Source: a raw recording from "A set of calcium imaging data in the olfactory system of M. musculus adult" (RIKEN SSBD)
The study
In vivo two-photon GCaMP imaging of the adult mouse olfactory system, from sensory neurons to mitral/tufted cells, comparing activity during nasal airflow (natural breathing, artificial sniffing or continuous flow) and during odors at several dilutions.

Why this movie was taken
It is one trial of a series with benzaldehyde or valeraldehyde under periodic or continuous airflow. Here the odor is benzaldehyde 1:100 with periodic airflow, one artificial sniff per 0.6 s (inferred from labels and, for the airflow, the series' signals). The cells are mitral/tufted cells, inferred to be dendrites in glomeruli; the GCaMP variant is not recorded. Both panels show the same 509 x 24 µm strip, 0.66 µm per pixel (enlarged 3x). Top: fluorescence in gray, lightly smoothed. Bottom: dF/F against the mean of 47-52 s, 4 µm blur: black no change, red +30%, yellow +80%, white +150% or more, blue -25%, cyan -50%. 207 frames, 0.106 s apart, each the mean of 3 scans, cover 47.0 to 68.8 s of a 76 s recording. Odor onset at about 54 s is inferred from sampled trials, not recorded. There is no motion or bleaching correction, and detector offset is not subtracted.

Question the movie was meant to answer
Does calcium along the strip change with the airflow or the odor, and if so where, when and in which direction?

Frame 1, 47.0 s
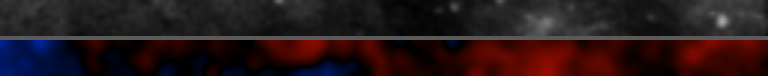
Mitral and tufted cells carry the olfactory bulb's output, and this strip probably crosses their dendritic tufts in several neighbouring glomeruli. In each glomerulus, axons of sensory neurons expressing one receptor type release glutamate onto the tufts, while periglomerular and short-axon cells supply inhibition. Depolarization and spiking let calcium into the dendrites, where GCaMP reports it; a fall in signal can mean that inhibition has reduced ongoing firing. In other work, sensory neurons also respond to the mechanical push of airflow, so sniffing alone can drive some glomeruli rhythmically. Benzaldehyde, expected near 54 s, will test how odor input adds to or overrides that rhythm.

At present the tissue is in its pre-odor state, presumably receiving one artificial sniff per 0.6 s. Resting GCaMP is dim and diffuse, as expected of tangled neuropil, with a few compact bright spots that could be thick dendrites or small somata. Calcium is modestly above its 47–52 s mean around the brighter neuropil, by roughly 30% or less, and below it at the opposite end, so the glomerular regions are not in step. One frame cannot separate sniff phase from spontaneous activity, noise or slight movement, and the baseline itself averages over about eight sniffs.

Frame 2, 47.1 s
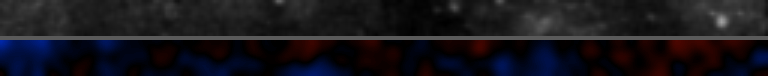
The glomerular tufts lose their modest calcium elevation within about 0.1 s. The brighter neuropil, about 15% above its mean on average a moment ago, is now slightly below it. Calcium near the brightest compact structure stays weakly raised, while the opposite end of the strip remains low.

If this is neural, the tufts may be passing from the excited to the quiet part of a sniff cycle, as glutamate input wanes and periglomerular inhibition follows. Calcium must be cleared and GCaMP must release it before the signal can fall, so losing the whole elevation in 0.1 s is fast, but the patch may already have been partway down from an earlier peak. Tissue movement is a weak rival in the plane of the image: the compact structure shifts by only about 0.3 µm, against a patch tens of micrometres wide. Movement in depth and noise are not excluded.

The earlier pattern of raised glomerular regions should therefore not be read as stable differences in activity. A repeat every 0.6 s would favor sniff-locking, though periodic movement would still have to be excluded.

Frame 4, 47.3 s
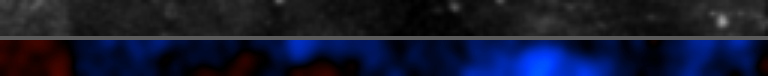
The tufts in the brighter neuropil keep losing calcium, while those at the opposite end of the strip gain it. The bright patch dims step by step to roughly 20-30% below its mean, and most of the strip between falls more weakly. The far end rises from below its mean to slightly above it, so the two regions have swapped sign in about 0.3 s.

Half a sniff cycle is also 0.3 s, so the tufts may be following the airflow in opposite phases. In other work, mitral and tufted cells lock differently to the sniff rhythm [PMC7378796], and inhibition is thought to help set their timing. The low phase here would then be waning input plus inhibition, with GCaMP decay smoothing the fall.

The compact bright spots hold position, so sideways movement is a poor explanation, though movement in depth remains possible. The rising region ends at a straight edge, which could be a glomerular border or a joint in the scan. One reversal does not establish a rhythm.

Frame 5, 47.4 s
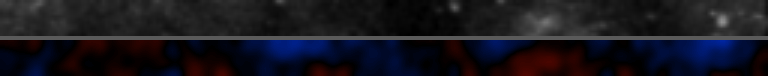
The tufts in the brighter neuropil regain their signal within about 0.1 s, climbing from roughly 20-25% below their mean to about 5-10% above it, while those at the far end slip back to about baseline. A volley of sensory glutamate, delivered by the next sniff, could open calcium channels fast enough for such a rise.

The timing is compatible with sniffing. The patch was already high and falling when the movie began at 47.0 s, so its previous peak probably came earlier, and the present rise has not yet peaked; the true interval may therefore be close to 0.6 s. The rise takes about as long as a single frame, as fast calcium entry should. The neuropil's texture reappears with the signal, but the neighboring compact spots neither move nor sharpen appreciably, so a return of tissue to the focal plane is the less likely cause.

The far end has passed through its own brief rise while the patch was low, and it stops at the same straight edge. That fits tufts on another sniff phase as well as it fits a scanning effect; a repeat would tell them apart.

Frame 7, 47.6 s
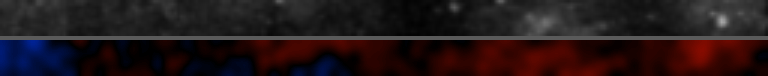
The tufts in the brighter neuropil reach a brief calcium peak near 47.5 s, about 25-35% above their mean, then fall to roughly 10% by 47.6 s. Tufts around the brightest compact structure rise from below their mean and hold as the first patch drops, peaking very slightly later, while the far end falls below its own mean. A sniff-driven glutamate volley could excite several glomeruli together, with small delays set by airflow, receptor neurons and local inhibition.

The peak comes about 0.5 s after the first high frame, and the earlier peak probably preceded the movie, so a 0.6 s cycle is in keeping with it.

Losing over half the elevation in 0.1 s is fast for GCaMP, though a brief burst sampled every 0.1 s would look much like this. Compact spots change only by a few percent as the patch swings, so movement in depth can contribute little. The far end is low again while the patch is high and was high while the patch was low, which points to tufts of another glomerulus preferring a different part of the sniff.

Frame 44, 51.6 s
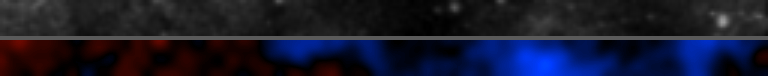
The tufts in the brighter neuropil are cycling with a period of 0.60 s, matching the inferred artificial sniff. Their calcium climbs from about 22% below the mean to nearly 30% above (up to 40% locally) within 0.2 s, then falls over about 0.4 s to the present trough, and the size barely changes from sniff to sniff. Airflow alone probably drives receptor axons to release glutamate in bursts here, before the expected odor; in other work artificial sniffing of clean air activates about half of glomeruli [PMC13116878]. A companion trial with continuous airflow shows no such swing here.

The rise outpaces the decay, as GCaMP should, and the tissue's small movements are not in step with the calcium, so movement is not the main cause.

The rhythm is shared more widely than the bright patch. Tufts around the brightest compact structure follow it by about 0.06 s with half the size, and those just across the straight border show only about 5%. Far-end tufts run roughly opposite, high when the patch is low, and so may belong to a glomerulus preferring another sniff phase.

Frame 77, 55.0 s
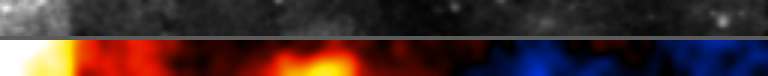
Benzaldehyde has probably reached the receptor neurons, and the far-end tufts now respond strongly. They were near baseline at 54.4 s, rose within one frame and passed 150% above their mean by 54.6 s, probably to near 250% judging from the raw fluorescence; by now they have dropped to about 140%. Tufts just across the straight border peaked together with them near 85%, but have fallen to about 30%. The tufts next to these made a smaller, equally brief rise to about 40%. A third group, between them and the brighter neuropil, climbed gradually to 50% on average and over 80% locally at 54.9 s. Weaker receptor input or early inhibition could delay this group.

The response starts as the brighter neuropil makes its sniff-locked rise, so odor seems to arrive with that inhalation. That patch reaches only about 10%, against nearly 30% on earlier sniffs, then settles at about 12% below its mean, not as low as its usual trough. What it has lost so far is the airflow-driven rise. Odor-evoked inhibition, or weaker receptor input, could do this, though one cycle cannot separate them. The steady brightest structure argues against a focus shift.

The straight border stays fixed, so it is a real divide, either between glomeruli or a joint between separately scanned fields.

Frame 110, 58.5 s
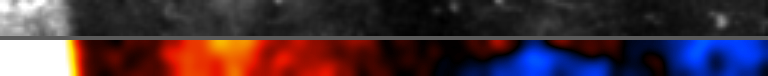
Benzaldehyde now drives a strong, sniff-paced response in several glomeruli, each with its own course. Far-end tufts cycle with every sniff, from about 105-150% up to roughly 250-280% by raw fluorescence. Their apparent plateau is largely the 150% display ceiling, but calcium does not clear between sniffs. Border tufts jump from near baseline within 0.1 s and decay over 0.3 s, with peaks shrinking from about 75% to 50%. The next group along does the reverse, growing sniff by sniff from about 65% to 100%, and peaks about 0.05 s later. The third group weakens from about 40% to 25%. In other work, glutamate input to mitral and tufted dendrites likewise facilitates, adapts or is suppressed over successive inhalations [PMC8059884], so input may set much of this diversity.

The brighter neuropil has had no swing since about 55.5 s and sits 15-20% below its mean, close to its old trough between sniffs, so what has gone is mainly its airflow-driven excitation. Tufts around the brightest compact structure have sunk to about 20%, below their old trough, so some ongoing activity may be lost there too. Lateral inhibition by periglomerular and short-axon cells is possible; receptor antagonism or reduced glutamate release are others, and in that study calcium suppression nearly always came with suppressed glutamate input. Lateral tissue shift is still small and came after the swing vanished, so it is not the cause.

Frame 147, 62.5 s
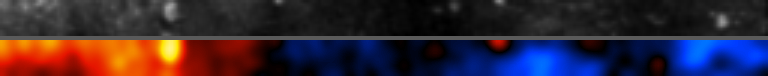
The tufts have passed through an abrupt change in drive, probably the end of benzaldehyde delivery. After the response near 60.1 s every odor-driven group skips a beat: border and neighboring tufts dip slightly below baseline by 60.8 s, and the far end decays steadily from about 60.4 s to near baseline at 60.9 s. Evoked responses end at about the same time in companion trials, so odor offset near 60.4 s is likely.

The beat resumes at about 61.1 s, about 0.17 s ahead of its old schedule, so either the airflow timing or the preferred phase has changed. Border tufts come back stronger, from about 50% to 110%. The far end reaches 60-80%, about 0.1 s behind them, and clears between sniffs. The next group has dropped from 100% to about 45% and no longer trails the border tufts, and the third group is almost silent. A companion trial with continuous airflow shows no such rhythm after benzaldehyde, so it needs airflow pulses; each may carry leftover odor, or tufts may be released from inhibition.

A compact structure among these tufts, faint before, flares with the first returning sniff and pulses with every one. It brightens during odor in companion trials too, so it is probably a soma or thick dendrite becoming active, not one moved into focus.

The brighter neuropil remains about 25% below its mean without its swing. With far-end drive down, lateral inhibition from those glomeruli alone explains this poorly; slow inhibition or weaker receptor input could. A half-micrometre tissue shift between 58 and 61 s came too late to cause the loss.

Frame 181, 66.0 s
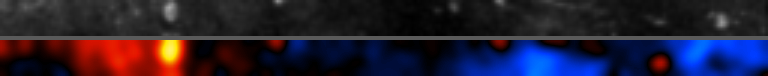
The far-end tufts are losing their remaining drive. Their peaks have dropped from about 60-80% to about 20% on average, with troughs about 12% below their mean, approaching the size of their pre-odor cycling, so odor drive has probably cleared or adapted further. Tufts across the border still peak near 80%, less than the 110% before, and fall to about 5%.

Within each sniff, the group next to the border tufts now rises first, by about 0.05 s, and the far end last, about 0.08 s after the border tufts. During odor that group trailed the border tufts by a similar amount, so their order has reversed. Different receptor latencies or inhibitory delays, changing as odor drive fades, could set this order, which a single common movement would not readily produce.

The brighter neuropil remains about 25% below its mean (over 30% locally) without its swing, although odor drive elsewhere has waned. A thin process beside it gradually becomes clearer, so the focal plane may have drifted slightly. Yet the swing vanished in the first sniffs of odor, before any measurable drift, so lasting inhibition or weaker receptor input are better explanations for its absence.

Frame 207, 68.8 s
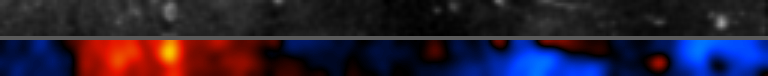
The glomerular tufts are settling toward weaker sniff-driven activity, as expected if benzaldehyde has cleared or receptor adaptation has deepened. Border tufts now peak near 40%, about 50% locally, down from about 80%, and dip slightly below baseline. Far-end tufts reach only about 10% and fall to nearly 20% below. The order within each sniff persists: the group next to the border tufts starts rising first, now by almost 0.1 s, border tufts follow, and the far end comes last by about 0.06 s. Weaker responses keep their order while the first lead lengthens, which suggests different input latencies or local inhibition.

The compact structure among the border tufts swings between about 40 and 90%, fading along with its neighbors but not clearing between sniffs. That pairing suggests continued firing or slower calcium handling in an active soma or dendrite.

The brighter neuropil stays about 25% below its mean (over 30% locally) without its swing, although excitation elsewhere has faded. The thin process beside it brightens once per sniff, so some airflow drive still reaches dendrites here. The tissue has stayed within about a micrometre of its starting position, so focal drift may affect the late appearance of these fine structures, but lasting loss of airflow-driven input, by inhibition or at the receptor, better explains the absent swing.

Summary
Each inhalation probably drives receptor axons to release glutamate onto mitral/tufted tufts, whose calcium entry GCaMP reports; local inhibition can offset that drive. From 47.0 to about 54 s, airflow paced the strip: the brighter neuropil swung from about 22% below to nearly 30% above its mean every 0.60 s, border tufts showed a weak 5% rhythm, and far-end tufts ran roughly opposite. At about 54.5 s, benzaldehyde presumably arrived. Far-end tufts rose past the 150% display ceiling and cycled with each sniff between roughly 105-150% and 250-280%. Border tufts weakened from about 85% to 50% over successive sniffs while the group beside them grew to 100%. The brighter neuropil lost its swing and stayed 12-20% below its mean, near its old trough.

After 60.1 s all odor-driven groups skipped a sniff, and the far end decayed to baseline by 60.9 s, consistent with odor offset. Sniff-paced responses then returned from 61.1 s, strongest in border tufts (110%), and faded to about 40% by 68.8 s. The brighter neuropil never regained its swing.

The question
Largely answered. Calcium changes with both airflow and odor, differently along the strip. Airflow alone drives the brighter neuropil and the tufts around the brightest compact structure, weakly drives others, and moves far-end tufts in near-opposite phase. Companion trials with continuous airflow lack this rhythm. From about 54.5 s, odor raises far-end tufts, border tufts and the two groups beyond them, while the brighter neuropil loses its airflow response within two sniffs. In companion valeraldehyde trials with the same airflow that patch keeps most of its swing and fully regains it, so the lasting loss is specific to the benzaldehyde trial.

The excitation and the lost swing are clear. Whether the neuropil is inhibited below its resting level is less secure, because it stays near its former trough and slow drift or bleaching could add a few percent. Tissue moved only about 0.5 µm, mostly after 58 s, too late to explain the loss. Odor and airflow timing are inferred from the signals.

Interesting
1. Border tufts skip a sniff at 60.4-60.9 s, then respond more strongly to airflow pulses than during odor. A companion benzaldehyde trial with continuous airflow shows no such rhythm, nor do valeraldehyde trials. Leftover benzaldehyde carried by each pulse, or release from inhibition, could explain it. The beat also returns about 0.17 s ahead of schedule, so a change in airflow timing is possible. A compact structure flares with it, as it does during odor in companion trials, so it is probably an active cell. Valve, pressure and odor-concentration records would separate these.

2. The brighter neuropil loses its airflow response and does not recover in at least 8 s after odor. Lateral inhibition, receptor antagonism or reduced glutamate release could do this; in other work suppressed mitral/tufted calcium nearly always came with suppressed glutamate input [PMC8059884]. I am confident of the loss, not its cause. Glutamate imaging in the same glomerulus and blocking GABA receptors would test it.

3. The group beside the border tufts trails them by about 0.05 s during odor but leads by up to 0.09 s afterwards, with the far end last. Receptor latency or inhibitory delay could set this. The reversal repeats over many sniffs, but each delay is under one frame. Faster imaging with simultaneous receptor-axon imaging would test it.

